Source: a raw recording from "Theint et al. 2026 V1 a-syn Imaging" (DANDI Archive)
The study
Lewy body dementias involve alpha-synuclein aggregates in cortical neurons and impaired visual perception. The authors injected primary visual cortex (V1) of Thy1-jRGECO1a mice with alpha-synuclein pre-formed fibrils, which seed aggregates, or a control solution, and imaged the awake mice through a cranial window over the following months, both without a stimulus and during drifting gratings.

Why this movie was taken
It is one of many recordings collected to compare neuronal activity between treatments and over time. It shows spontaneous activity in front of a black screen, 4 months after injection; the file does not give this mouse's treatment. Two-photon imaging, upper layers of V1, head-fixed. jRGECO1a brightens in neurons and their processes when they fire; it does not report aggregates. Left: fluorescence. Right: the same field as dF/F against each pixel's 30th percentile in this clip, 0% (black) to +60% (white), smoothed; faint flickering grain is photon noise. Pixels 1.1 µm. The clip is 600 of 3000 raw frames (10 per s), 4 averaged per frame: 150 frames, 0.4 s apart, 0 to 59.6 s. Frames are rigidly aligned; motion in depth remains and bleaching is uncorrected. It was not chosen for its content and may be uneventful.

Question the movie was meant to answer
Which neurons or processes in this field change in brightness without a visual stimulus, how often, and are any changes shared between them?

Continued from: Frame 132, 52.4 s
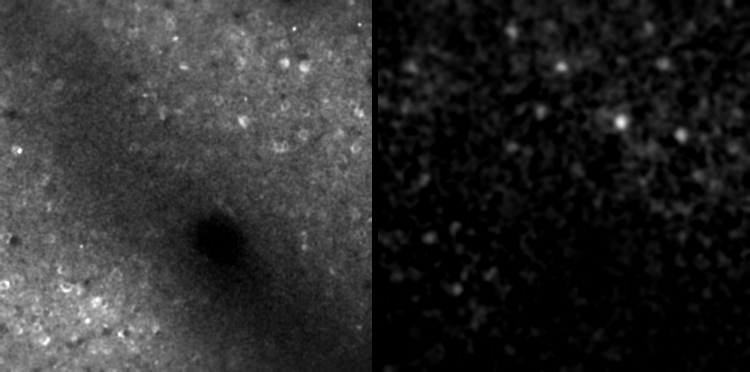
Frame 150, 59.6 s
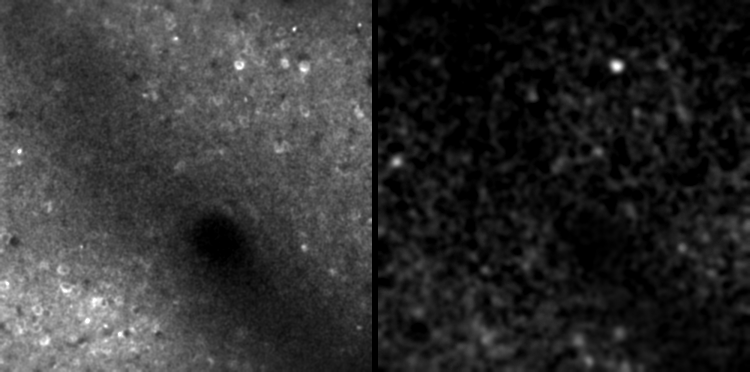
The circuit ends the clip as it began, with a few neurons firing in a changing cast over field-wide swings. At 53.6 s somata stand out beside the band, at the cluster side's lower edge and, as a close pair, at the outer edge across the band. One member is raised again at 54.8 s and from 57.6 to 58.8 s, at times with a different adjacent cell. It is also one of the two brightest cells of the first 1.6 s and was seldom raised in between, so a return to the starting focus may explain this pairing better than shared firing. The compact spot beyond the vessel patch flares again at 54.4 s as neuropil falls.

Nearly everything is about 9% below its usual level at 56.0 s. Neuropil then rises mainly around the cluster at 57.2 s and across the band at 58.4 s, as regional input or changing tilt could produce. At 57.6 s a ring across the band brightens in place beside a dimmer adjacent ring.

By 59.6 s a neuron across the band is intense where a faint ring lay before, probably a burst. Over this minute most cells fire briefly and separately, but neuropil swings are shared and more cells are active when it is high; the pair at 12.8 to 13.2 s remains the best joint event.

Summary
Excitatory V1 neurons carry jRGECO1a, which brightens when spiking lets calcium in and, in published Thy1 lines, halves within about 0.1 to 0.2 s (PMC6181368). With no visual stimulus, firing should reflect recurrent cortical activity, thalamic input and the animal's state.

Throughout the minute, a sparse, changing cast of cells brightened on both sides of the vessel shadow. The two brightest at the start flared again at 1.2 and 1.6 s. Two neurons about 67 µm apart fired together at 12.8–13.2 s. Rings flared and stayed in place at 24.0, 44.0, 46.4 and 51.6–52.0 s, and a soma flared with its processes at 27.6 s. From about 29.6 to 38 s few cells stood out.

Neuropil also rose and fell together over the field by up to about 10% either way, often within 0.4 s, with lows at 5.6, 10.8, 21.6, 39.2–40.4, 42.8 and 56.0 s. Steady bright puncta did not follow these swings, and capillary cross-sections kept their contrast. That excludes changing excitation or overlying blood as the main cause and gives displacement little support. Shared neuropil activity is the likelier cause, with focus affecting some spots.

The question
Largely answered for this minute. About 80 small spots, mostly somata, rose at least once clearly above their surroundings, giving about 180 rises, typically two per spot. About three quarters lasted one 0.4 s frame, but counts depend on the threshold and include some focus changes. The best evidence is in cells that keep their outline (24.0, 44.0, 46.4, 51.6–52.0 s). The edge cell beside a bright punctum repeated most often. Processes brightened with their soma at 27.6 s, the best candidate dendrite.

Some changes are shared. Neuropil on the two sides of the band varied nearly together (correlation 0.87), and more spots were active when it was high, about 2.3 per frame against 0.9 when low. Somata coincided slightly more often than chance, but pairs were on average uncorrelated at any distance. Joint events such as 12.8–13.2 and 28.4 s are single examples. Depth motion was not measured independently, and the clip says nothing about treatment.

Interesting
1. Two cells fire together once at 12.8–13.2 s, yet each later fires without the other (26.4, 44.0, 52.4 s). They may receive partly common input. Confidence is high for the joint event, low for a link. Longer recording with pairwise correlation against distance would test this.

2. Neuropil swings over the whole field while somata stay mostly independent; at 33.2 s it makes the largest rise with no strongly firing soma. Axons and dendrites carrying shared input could produce this, and earlier work in V1 found neuropil fluctuations coherent over at least 200 µm and far more correlated than cells (PMC5519560). Confidence is moderate. Running, face and pupil recordings with a calcium-independent fluorophore would test it and settle the role of depth motion.

3. A few tiny bright puncta persist almost unchanged throughout. They could be lipofuscin or indicator trapped in lysosomes, which is known in these mice (PMC6181368); nothing identifies them as aggregates. By contrast, two compact spots beyond the vessel patch, about 13 µm apart, tend to alternate (27.6, 42.4, 44.8, 48.4, 54.4 s), probably partly through focus. Confidence is high for persistence and low for identity. Emission spectra, depth stacks and lysosomal staining would test this.

